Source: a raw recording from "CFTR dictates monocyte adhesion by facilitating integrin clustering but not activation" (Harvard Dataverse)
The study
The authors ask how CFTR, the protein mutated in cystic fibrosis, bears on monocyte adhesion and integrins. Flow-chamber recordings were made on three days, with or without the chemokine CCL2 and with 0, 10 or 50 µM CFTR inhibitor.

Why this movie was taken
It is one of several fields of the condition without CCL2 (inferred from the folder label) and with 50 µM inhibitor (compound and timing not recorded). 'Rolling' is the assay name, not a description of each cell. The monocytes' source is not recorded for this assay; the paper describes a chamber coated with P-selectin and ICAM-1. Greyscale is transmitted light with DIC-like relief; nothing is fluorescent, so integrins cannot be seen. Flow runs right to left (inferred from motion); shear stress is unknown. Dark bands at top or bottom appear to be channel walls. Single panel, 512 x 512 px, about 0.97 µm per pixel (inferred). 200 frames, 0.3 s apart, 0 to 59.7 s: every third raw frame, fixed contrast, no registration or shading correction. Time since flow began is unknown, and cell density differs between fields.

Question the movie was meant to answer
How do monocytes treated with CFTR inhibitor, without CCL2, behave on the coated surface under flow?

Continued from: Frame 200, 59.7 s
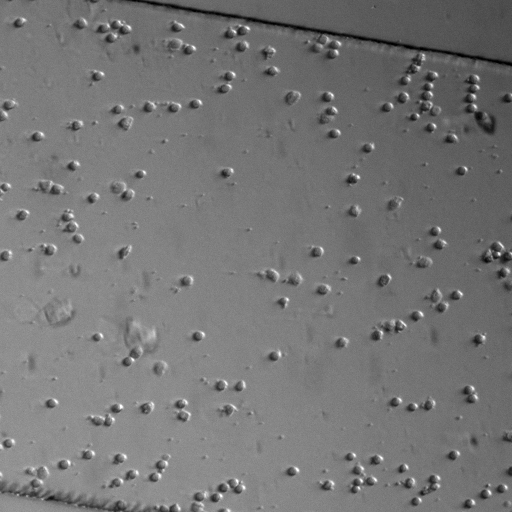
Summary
Monocytes here are held by two kinds of attachment. Most roll, as expected of fast PSGL-1 bonds to P-selectin that break and re-form under flow. From the first second to 59.7 s, rollers keep a median of about 3 µm/s, most between 1.3 and 6 µm/s, with hops of 10–30 µm; in other work, loss of a single load-bearing tether gives a rolling neutrophil a forward microjump [PMC4928115]. A minority, including many grainy cells and several round ones, stays fixed for the whole minute, by integrin–ICAM-1 bonds, damage or nonspecific sticking.

A large aggregate creeps until 2.7 s and is swept away by 3.0 s, leaving about a dozen individually tethered cells; single cells elsewhere keep their pace, so no general flow surge is evident. Afterwards rolling, slipping, recapture and release recur. A linked pair slips at 5.7 s and is caught by 6.0 s; a smeared midchannel roller brakes by 24.6 s; a slow creeper is lost by 34.5 s. Losses are scattered in time as if independent. Held cells delay or deflect rollers but rarely secure them, and clusters form and open as speeds differ. Rollers fall from about 160 to 95 between 4 and 57 s while fixed cells stay near 70, so the fixed share rises without more cells becoming fixed. Entries and downstream exits are similar in number, so detachment within the field probably causes most of the fall.

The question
Partly answered. In the inhibitor-labelled condition without CCL2, most monocytes roll slowly and unevenly, a minority holds firmly, and single cells slip, recover or detach. The 0.0–0.9 s frames show the initial rolling; 0.0, 18.6, 35.1 and 59.7 s show the same cells fixed among moving neighbours. Release without lasting rescue is seen at 20.4–20.7 and 55.2–56.1 s, and recapture at 24.6 s and in the last 0.6 s.

The movie cannot show whether CFTR inhibition raised, lowered or left unchanged rolling, arrest or integrin activity. Same-day fields vary too much for one field to decide: away from the walls, the share moving slower than 0.33 µm/s is 48% here, 20% and 69% in two other 50 µM fields, and 28% and 73% in two untreated fields. Median rolling speeds overlap only loosely (2.0–3.1 against 1.1–2.7 µm/s), and cell number rises in some fields and falls in others under either treatment. An answer needs many fields with matched shear, density and time since flow began, the 10 µM dose, and evidence for which receptor holds the fixed cells.

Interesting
1. Rollers keep their own pace. Among 153 cells tracked long enough, about half of the variation in 6 s speeds lies between cells rather than within them, and median speed differs little across the channel (3.2–3.8 µm/s). One near-wall-half cell travels at about 1.3 µm/s throughout, while a midchannel particle-bearing cell averages 3.7 µm/s for 52 s. Stable differences in PSGL-1 or microvilli could explain this, as could streaks of uneven coating. Good confidence in the persistence, low in the cause. Stain PSGL-1 on tracked cells and map coating density.

2. Rollers line up across the flow, beside held cells, near the far wall at 59.7 s. Obstruction, disturbed flow or weak leukocyte contacts through L-selectin could cause this. The columns are clear; the cause is uncertain. Compare spacing with randomized positions, vary cell density and block L-selectin.

3. Some round monocytes hold firmly without added CCL2. P-selectin binding alone can activate β2 integrins in neutrophils within a second near the bond [PMC9692129], so selectin signalling is a candidate beside a pre-activated subset, dense coating patches or nonspecific sticking. Untreated fields also contain fixed cells, so holding does not require the inhibitor. Holding is certain, its cause unknown. Block β2 integrins, omit ICAM-1, and add viability and active-integrin stains.

